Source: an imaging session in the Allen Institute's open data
# One step short: a motor cortex neuron that goes quiet as its reward comes near

A mouse could earn water by activating a single neuron in its motor cortex. Each burst of that cell pulled a drinking spout closer, and nine steps of the spout earned a drop. But the tongue could touch the spout before the ninth step, and when the mouse licked at it the neuron almost stopped bursting. The cell's own success seems to have brought on the state in which it worked worst. The last step, with the spout about half a millimetre short of the goal, came at 40% of the rate of the early ones.

This session shows how a neuron's existing ties to behaviour can limit its use as a control signal. The cell started trials faster after a reward, and perhaps with practice. Neither raised the share of trials that ended in water.

## The circuit and the task

The 18 recorded cells lay 125 micrometres deep in the primary motor cortex of a five-month-old female mouse, in upper layer 2/3. This layer combines sensory input with local activity and excites the deeper neurons that carry commands out of the cortex. The mouse made the red calcium indicator jRGECO1a under the Thy1 promoter, which labels cortical pyramidal cells (Dana and colleagues, 2018), so these were probably excitatory neurons. Its noradrenaline neurons had also been targeted with an axonal indicator, but the signals here have the size and individuality of cell bodies.

One cell, the conditioned neuron, was coupled to the spout. Each trial began with the spout withdrawing and a tone sounding. For the next ten seconds, fluorescence more than about 56% above the cell's baseline could advance the spout in steps of 0.68 millimetres, with a delay of roughly a tenth of a second. After the ninth step, a lick released water. Licking earlier carried no penalty. The threshold never changed, though the water valve opened a quarter longer from trial 65. The mouse earned water on 58 of 115 trials in 20 minutes.

The neuron produced about 12 bursts a minute, each typically 80% above baseline and a little over half a second long. A typical burst bought three steps, so a reward usually needed several. Activity below is given as per cent above a cell's baseline fluorescence, and differences as points on that scale.

In other mice, this task is learned within tens of trials, and the conditioned neuron gains more activity than its neighbours (Daie and colleagues, 2026 preprint). How much earlier training this mouse had is unknown.

## The neuron is weakest when one more step would pay

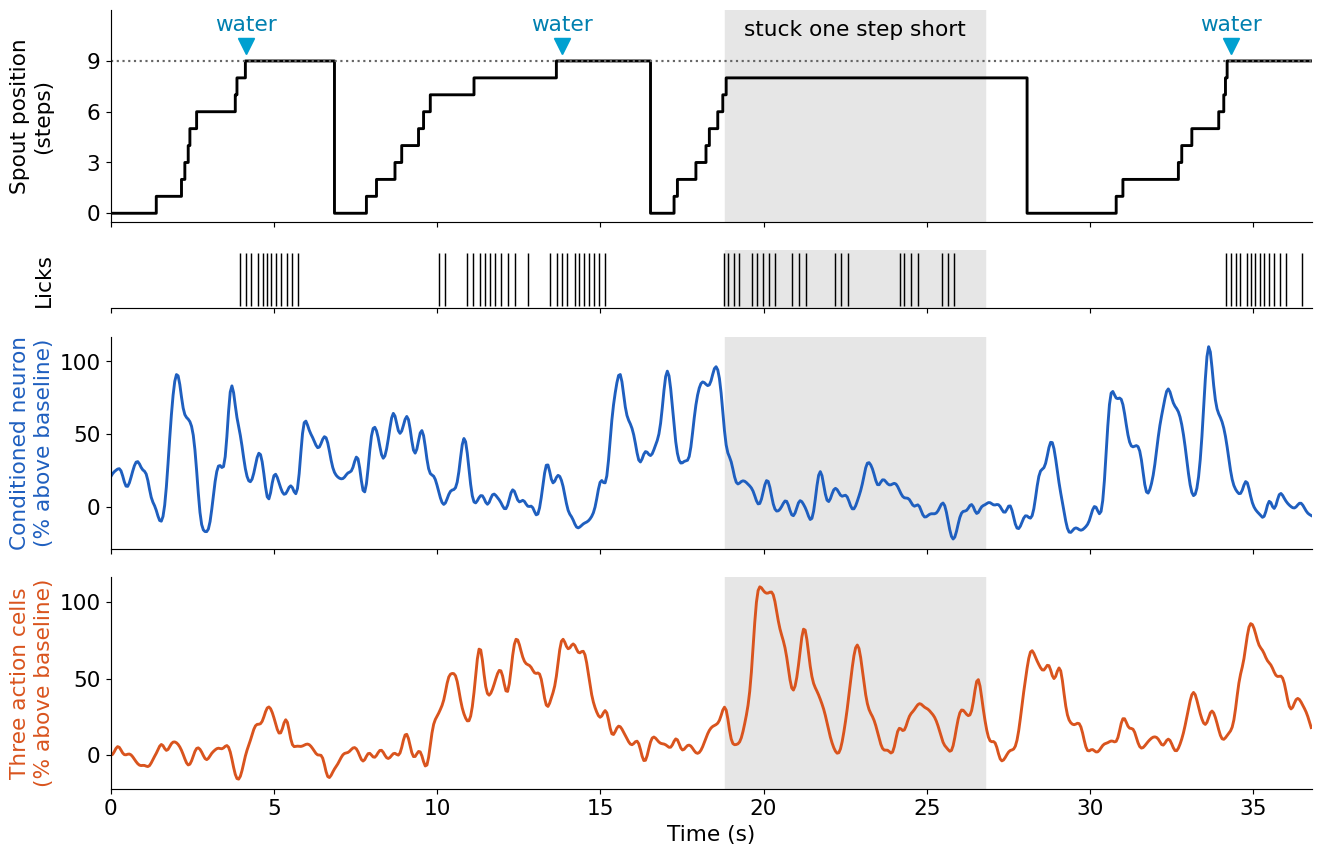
These four consecutive trials include one of the longest stalls. In the third, the neuron brings the spout eight steps in about two seconds. The mouse starts licking, three neighbouring cells become active, and the conditioned neuron stays quiet for the remaining eight seconds. It bursts again once the spout has been taken away.

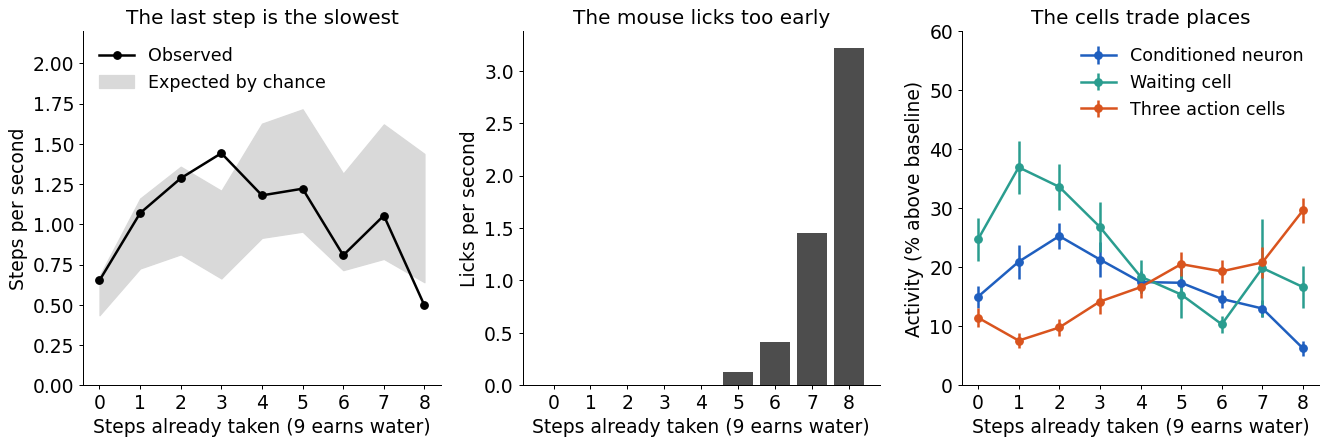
The same pattern holds across the session. With the spout one to three steps along, the neuron drove 1.24 steps a second, and at eight steps only 0.50. The last step thus came at 40% of the early rate (95% interval, 27 to 61%). The same train of steps, entered at random starting times, gives no such slowing; its range is the grey band in the figure. The neuron averaged 22% above baseline at the early steps and 6% at the eighth. Because a burst there ends the wait, chance alone would give about 18% and 14%.

Tiring over the trial does not explain this. Between two and four seconds into a trial, the neuron averaged 22% if the spout was still far off and 7% if it was one step short.

The spout reached the eighth step on 79 trials. On 37 it went on within half a second, usually carried by the burst already under way. On 20 of the 57 failed trials it stayed there, nearly always with the mouse licking, for a median of 2.3 seconds and as long as 8.5. Some trials would end there by chance, about 14 of them, so the slow last step is firmer evidence than this count.

The probable cause is the animal's response to a nearby spout. The tongue first made contact at five steps, and at eight the mouse was licking 3.2 times a second.

## Licking a dry spout suppresses the neuron more than drinking does

Bursts began 14 times a minute when the mouse was not licking during a trial, and only about 3 times a minute during premature licking. The neuron's mean activity fell from 20% to 4%. The fall was nearly identical in the two halves of the session. Nearness and licking went together, so their effects cannot be fully separated.

Licking shakes the brain, and a cell that slips out of place looks dimmer. That probably contributes here, since the neuron's lowest fluorescence values dropped by about 5 points during licking. But even a 15% dimming would only halve the number of bursts seen. The neuron was also weaker during licking when the measured sideways shift of the brain was under half a micrometre (about 5% against 20%). Most of the loss therefore looks like a real fall in firing, although fast jolts were not captured.

Drinking also lowered the neuron, but only to 11%. In the second second of drinking, the mouse licked faster than at the same point after a dry bout began, 4.7 against 2.7 times a second. Yet the neuron stood at 16% against 9% (p = 0.02). Lick rate alone therefore does not set the suppression. Part of it may belong to the effort of getting at the spout, perhaps a posture, a forelimb movement or a surge of arousal. None of these was measured, and the brain also moved more during dry licking.

Other work offers two mechanisms. Local inhibitory cells, recruited by active neighbours, could hold the neuron down. Or it could lose the input fluctuations that make it fire at rest. In layer 5 of mouse motor cortex, movement quiets some neurons in that second way, while noradrenaline helps excite others (Schiemann and colleagues, 2015). Whether either applies to this cell is a guess.

## Neighbouring cells take opposite sides, and keep them

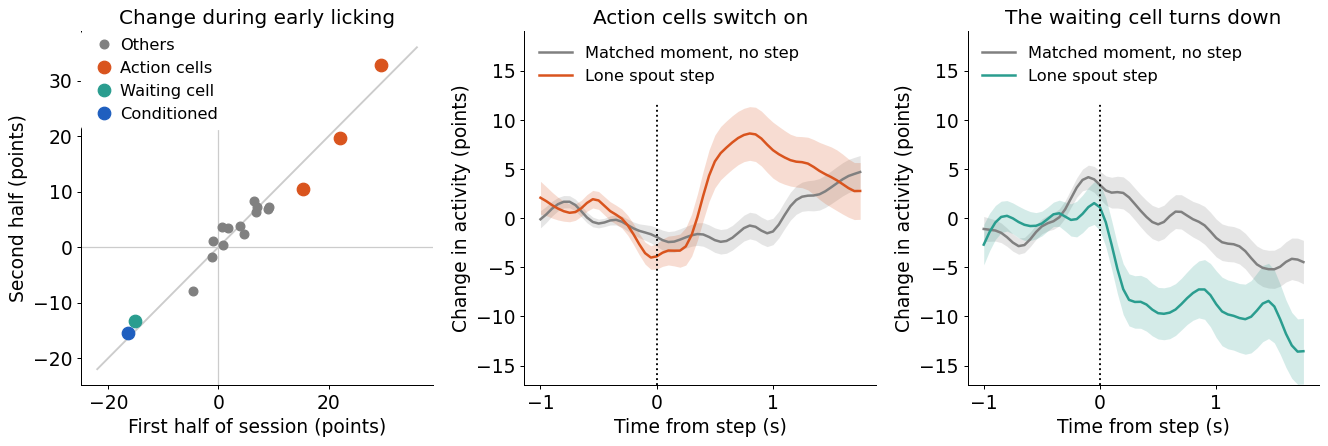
Five of the 18 cells were frequently active, and they split two ways. Three, called action cells here, rose by 31, 21 and 12 points during premature licking. The conditioned neuron fell by about 15 points, and another cell, called the waiting cell, fell by 13. As the spout went from the first few steps to the eighth, the action cells climbed from 10% to 30% and the waiting cell sank from 33% to 17%. All five kept their licking preference when the background glow of the tissue was discounted.

These preferences were stable. Across all 18 cells, the change during licking in the first half of the session matched that in the second with a correlation of 0.98 (left panel). Practice did not loosen the conditioned neuron's tie to behaviour, costly as that tie was.

The action cells are not simple licking cells either. They reached 33% in the first second of drinking, but sank to 15% in the next while the mouse licked on. At that point after a dry bout began, with slower licking, they still stood at 28%. The two strongest rose and fell together, with a correlation of 0.56. They had independent noise and some separate bursts, so they were distinct cells. Their correlation was still 0.52 with licks, spout position and trial events accounted for, which suggests a shared input tied to something unrecorded.

The two cells on the other side were hardly a team. The conditioned neuron and the waiting cell correlated at only 0.08. They appear to share a state in which firing is permitted, while separate inputs time their bursts. Task events predicted at most 12% of the five cells' fluctuations on held-out trials, so the division is a consistent bias on top of much unexplained activity.

## A moving spout seems enough to tip the circuit

Action cells tended to become active about a second after the conditioned neuron burst. The neuron might excite them through cortical connections. Alternatively, the influence might leave the brain, move the spout and return through the senses.

The apparatus supplied a partial test. Small rises in the neuron's signal, helped by noise, sometimes advanced the spout with no burst nearby. After 92 such lone steps, the action cells gained 7 points relative to comparable moments without a step (p < 0.001), beginning about 0.4 seconds after the spout moved. The two strongest carried the effect. The waiting cell lost 8 points (p = 0.003). Both effects were similar for the 70 steps that were not followed by any tongue contact.

The reverse case agrees. After 34 bursts that fell while the spout was disconnected, the action cells did not rise. That comparison is weaker, because these bursts came after a trial had ended, when those cells were often winding down anyway.

So a full burst is not needed to recruit the action cells, and the route probably runs through the outside world. Within 0.2 seconds of a step, a normally quiet cell dimmed briefly by about 10 points, as if the mouse had flinched and jolted the brain. The waiting cell's fall began at the same moment and may start as an artefact, but it outlasted the jolt. The action cells rose afterwards, which fits a movement better than a direct sensory response. Of the premature licking bouts, 82% began within a second of a step, against about half by chance. One link is less secure: the conditioned neuron's own dip after a lone step depended on which moments it was compared with. Its clear suppression came with a close spout and sustained licking.

## After a reward the neuron has a head start that it then loses

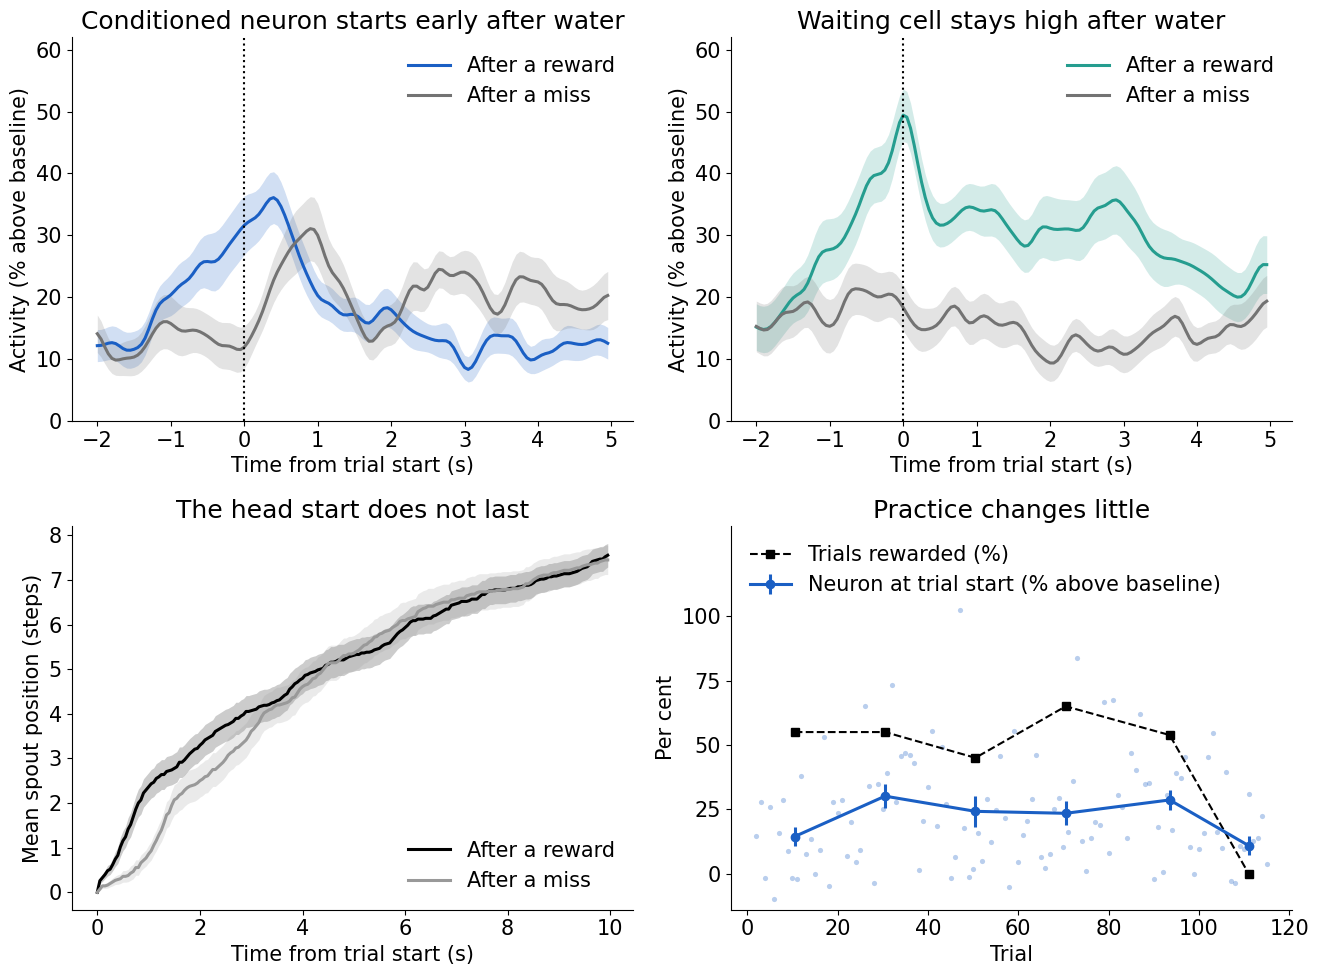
The circuit entered a trial differently after a reward. As drinking tailed off, nearly two seconds after the water, the conditioned neuron began to climb. Just before the next trial it stood at 25%, against 13% after a miss (p = 0.02). The action cells did the opposite, at 6% against 19%. After a miss, the conditioned neuron rose only once the spout had withdrawn and the tone had sounded, peaking about a second into the trial.

The waiting cell carried the outcome longest. One to four seconds into the next trial it averaged 32% after a reward and 14% after a miss. Around trial start, the five active cells together revealed the previous outcome on 74% of held-out trials, where chance is about 50%.

This need not be a memory of success. The pause was longer after a reward, about 3 seconds against 1.6 from a timeout, and that alone could give the head start. Two to three seconds after either ending, the conditioned neuron stood at about 26%. The waiting cell did differ then, at 37% against 17%. The brain image was also steadier after rewards, so that cell may reflect a mouse that has drunk and settled. Daie and colleagues likewise found activity that persists from a reward to the next trial, and in their mice more of it predicted faster trials.

Here the advantage was brief. The spout took 2.4 steps in the first second after a rewarded trial and 0.9 after a miss (p < 0.001). But the neuron was then weaker from one to four seconds, at about 15% against 20%. By five seconds the spout was equally far along, at 5.3 and 5.4 steps. The mouse succeeded on 47% of trials after a reward and 55% after a miss, a difference within chance.

A fast start was valuable in itself. Trials with at least three steps in the first two seconds succeeded 76% of the time, and the rest 30%. The lull after a reward also appeared while the spout was still out of reach, so early arrival at the eighth step does not explain it. Perhaps the neuron's spell of activity simply came sooner and ended sooner.

## Practice may have quickened the start, but success did not grow

After the first 20 trials, the conditioned neuron's activity in the two seconds around trial start rose from about 14% to 27%, and it stayed near that level until trial 106 (lower right panel; dots are single trials). This was the largest rise among the 18 cells. Its average over the whole trial stayed at 17%. The gain came mainly after rewards, from 10% to 33%, against 17% to 20% after misses, though only about ten early trials of each kind support that contrast.

The evidence is marginal. Allowing for the free choice of a dividing trial, p is about 0.05, or 0.1 if the last nine trials are counted. The mouse was also most restless in its first trials, and the image shifted by about a micrometre near trial 18. The rise therefore need not be learning, although the waiting cell, which also prefers stillness, showed no matching gain.

The spout's progress in the first two seconds nearly doubled, from 1.8 to 3.4 steps. Yet the mouse succeeded on 55% of the first 20 trials and 55% of the next 86. Premature licks rose from 2.4 to 5.7 per trial, and the share of trial time spent one step short went from 7% to 16%, a change still within chance. The licking rate at the eighth step stayed at about three a second. The mouse had not learned to hold back at the hard part of the task.

The last nine trials all failed. Bursts fell from about 10 to 7 a minute, and the neuron's baseline dropped 8% relative to the preceding 20 trials. The waiting cell's dropped as much, while most other cells changed by 3% or less. Against a fixed threshold, that baseline drop alone would account for roughly 40 to 60% of the lost time above threshold. Waning motivation and optical drift are both possible. The mouse still licked when the spout came close on the last trial.

## Most cells barely took part

Eleven of the 18 cells produced fewer than one large calcium event a minute, and two more produced only about two. Small events would have been lost in the noise, so these cells were not necessarily silent.

Seven of the eleven brightened by 2 to 8 points during premature licking. Such a weak, widespread rise probably comes largely from the surrounding mesh of axons and dendrites, or from movement of the tissue. One, the cell that dipped after spout steps, dimmed abruptly as licking began, in the manner of a motion artefact. Three did not change with licking.

The strong signals thus sat in a handful of neurons, as expected if inhibition keeps most upper-layer cells below threshold. The cells were picked by hand, so these fractions are not a census. It is still telling that most quiet cells brightened at the very times the conditioned neuron dimmed. That neuron was not riding a general wave of excitation.

## What this suggests

The measurements show, for one neuron in one mouse, that activity fell as the reward approached, that three neighbours did the opposite, and that 20 minutes of practice did not remove the stall. The interpretation is a negative feedback loop that passes through the animal. The neuron moves the spout, the spout draws the mouse into action, and action suppresses the neuron.

Behavioural research has a precedent. Chicks struggle to learn to walk away from a food cup that retreats when they approach it (Hershberger, 1986, as described by Dorfman and Gershman, 2019). The urge to approach a reward overrides the action that would earn it. This session may show the same conflict in the firing of a single cell.

That idea makes two untested predictions. Keeping the spout out of the tongue's reach until the final step should ease the stall. Coupling the spout to an action cell should reverse it, so that the spout speeds up as it comes near.

